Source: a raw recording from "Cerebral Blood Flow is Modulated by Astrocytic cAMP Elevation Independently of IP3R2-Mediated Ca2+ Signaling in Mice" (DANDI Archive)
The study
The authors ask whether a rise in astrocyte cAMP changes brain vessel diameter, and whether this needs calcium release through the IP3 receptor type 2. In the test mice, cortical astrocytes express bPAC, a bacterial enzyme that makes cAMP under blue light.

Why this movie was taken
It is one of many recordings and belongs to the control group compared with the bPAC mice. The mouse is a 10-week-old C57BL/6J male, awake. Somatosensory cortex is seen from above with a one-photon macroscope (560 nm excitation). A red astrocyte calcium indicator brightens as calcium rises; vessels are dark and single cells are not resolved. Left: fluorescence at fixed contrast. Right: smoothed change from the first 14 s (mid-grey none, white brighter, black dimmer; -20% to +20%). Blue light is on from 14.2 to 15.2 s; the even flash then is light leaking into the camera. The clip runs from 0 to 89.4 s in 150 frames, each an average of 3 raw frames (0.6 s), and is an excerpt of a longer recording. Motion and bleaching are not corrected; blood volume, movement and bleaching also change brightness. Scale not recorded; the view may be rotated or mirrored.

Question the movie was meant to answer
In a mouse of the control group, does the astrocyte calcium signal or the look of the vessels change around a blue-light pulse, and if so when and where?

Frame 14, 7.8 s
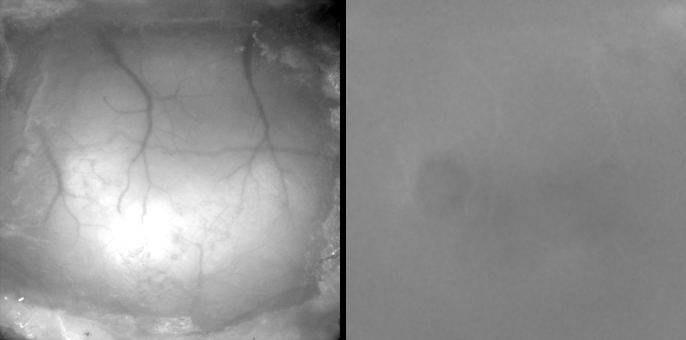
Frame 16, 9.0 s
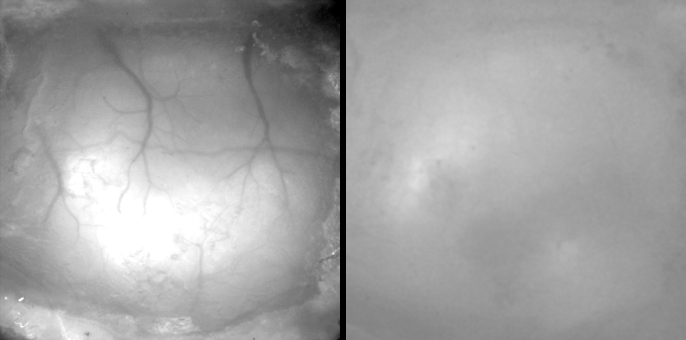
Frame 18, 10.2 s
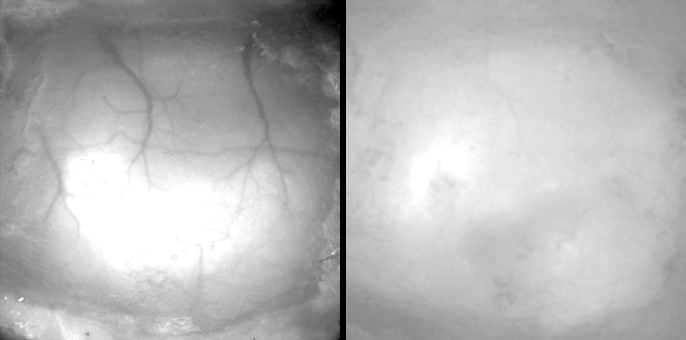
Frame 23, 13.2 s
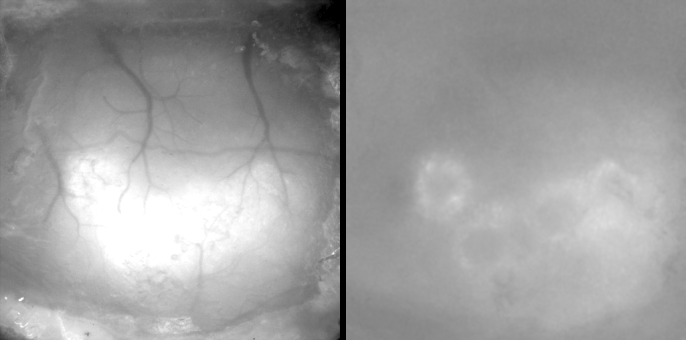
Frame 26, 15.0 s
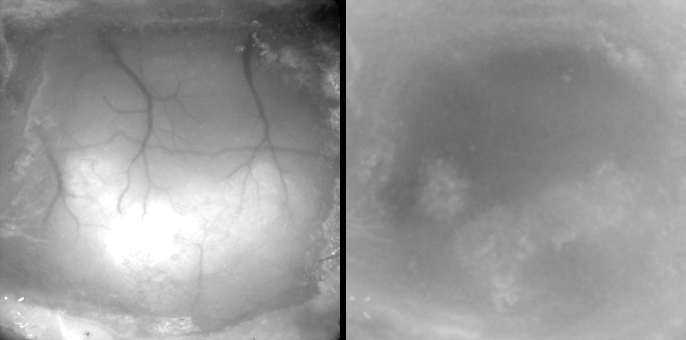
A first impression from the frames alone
Lighter vessel lines appear at the start of nearly every rise, about a second before the tissue peaks. Seen: the vessels turn lighter than nearby cortex at 7.8, 20.4, 27.6-28.2, 45.6, 58.2-59.4, 64.2, 71.4, 80.4-81.6 and 85.8 s. Most of these precede a tissue peak by about a second, even when the following rise is only a small bump. The notes report thin dark lines after the second surge, at 52.2 s, so the vessel signal may be biphasic. The lines are centred on the vessels, and neither tissue shift nor width change was found. Established: haemoglobin absorbs 560 nm light, and other work reports early haemoglobin loss in large draining veins at locomotion onset. Inference: a shared arousal drive may change vessel blood content or oxygenation before the astrocyte indicator peaks. If so, one-photon astrocyte recordings carry a vascular onset marker. Endfoot calcium or a narrowing too small to resolve could also produce it.

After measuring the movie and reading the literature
Vessels briefly lighten as astrocyte glow starts rising
In one awake control mouse, brain-surface vessels looked about half a percent lighter than the tissue beside them before all 10 measured peaks of the astrocyte signal, but the same small head start also appears away from vessels, so it is not shown to be a blood-vessel event.

Surface vessels do look lighter than the cortex beside them where the first reader said. Vessel contrast peaked before the tissue at 10 of 10 measured peaks, by a median of about one second, with changes of 0.1-0.8 log-percent against noise near 0.04. Lateral motion and display coding do not explain it.

The tests that would settle the cause could not be run: no second wavelength, behaviour record, calcium-insensitive dye or raw 5 Hz frames. What could be tested went partly against a vascular marker. The vessel trace is almost exactly the flank trace, gain 1.00, advanced by 0.08 s. Subtracting two such curves gives a trace that follows the rate of change, peaking about a second before the top, so one second is not a biological delay. Vessel contrast turned up before the tissue in 8 of 10 events, but usually while still recovering from the last dark phase. Vessel-free margins lead even more, by 0.18-0.25 s, and a margin trace plus the tissue trace fits vessel contrast better than the tissue and its rate of change in 5 of 5 awake movies in-sample, failing held out in one.

The change copies the absorption profile, is centred on the lumen, and appears in 24 of 24 segments in proportion to darkness. That fits either less blood absorption or more superficial light over every vessel. It argues against endfoot calcium. Blur fits worse but is not excluded.

Coupling to the rate of change recurs in 3 of 5 other movies, including a bPAC mouse; per-event leads there are 4 of 8, 2 of 2 and 7 of 10. A fourth awake movie mainly shows darkening. The anaesthetised movie has too few rises to be a strong control. In two animals vessels darken more on the fall than they lighten on the rise, which suits late vessel filling.

I favour a broad, slightly earlier light component seen more strongly over vessels (0.45), then a two-phase blood change (0.35), then axial motion (0.1). Depth projection in one-photon imaging could thus have made the effect; frame averaging could not make the vessel-flank difference but limits its timing.

Nearest opened paper: early haemoglobin loss in draining and meningeal veins at locomotion onset (PMC11931294), absent there from barrel artery and vein and independent of movement size. What remains new is only the timing against an astrocyte indicator. The source paper was not available. The result is real, small and mainly a caution for one-photon astrocyte imaging.

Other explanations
1. Vessel blood content or oxygenation changes in two phases (the reader's idea), about 0.35. For: absorption-shaped profile, dark phase after surges, haemoglobin absorbs 560 nm (established). Against: vessel-free margins lead more; all segments take part (24 of 24), whereas published early loss is in draining and meningeal veins only; rec_16130033 mainly darkens. Narrowing below resolution belongs here: FWHM is 4-8 px and blurred.
2. Residual axial motion or defocus, about 0.1. For: blur R2 0.49-0.62; brain texture and debris covary weakly (r -0.46, -0.56). Against: absorption scaling fits better; skull texture r -0.08. Not excluded.
3. Endfoot calcium, about 0.05: predicts edges or halo; change is centred on the lumen.
4. Other or unknown, about 0.05.
5. Zero-lag scaled copy: rejected (r -0.04). An advanced copy is not rejected; it fits almost perfectly.
6. Rolling shutter could add a row gradient, but not a vessel-versus-adjacent-flank difference (inference).

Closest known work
Nearest opened: PMC11931294, Eyre 2025. Awake mice; total haemoglobin falls early in draining and meningeal veins at locomotion onset, before the barrel artery and vein rise. Same: early loss of vessel absorption in awake cortex. Differs: no early fall in whisker artery or vein, and no dependence on locomotion size; here 24 of 24 segments take part, size is loosely graded (r 0.60 with steepest slope, 0.48 with rise, n 7), and the reference is an astrocyte indicator. Left as new: only the timing against one-photon astrocyte fluorescence, cause unproven.
PMC4181491 (opened), Gao and Drew abstract: most dural vessels constrict in locomotion, all pial vessels dilate.
PMC10487464 (passages): astrocyte optogenetics, macroscope, 560/40 excitation; passages read do not report this.
Not opened, abstracts only: PMC10089924, PMC11177117.

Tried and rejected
Zero-lag copy, lateral motion, resolved width change, chance alignment (circular shifts), and display coding (no-delay synthetic) were rejected. Defocus fits worse but is not excluded. Vessel-only origin was not supported: margins lead too. An independent pre-onset lead was not established. Dependence on event size is weak and inconsistent: r with steepest slope 0.60, -0.02, 0.35, 0.84 in main, rec_16130138, rec_16130033, rec_16130129. Not testable: raw rate, full recording, second wavelength, behaviour. Processing: averaging to 0.6 s cannot itself delay flank relative to vessel pixels (inference), but it makes 0.08 s a fitted sub-frame value; the excerpt limits event count; depth projection in one-photon imaging is itself the leading explanation.

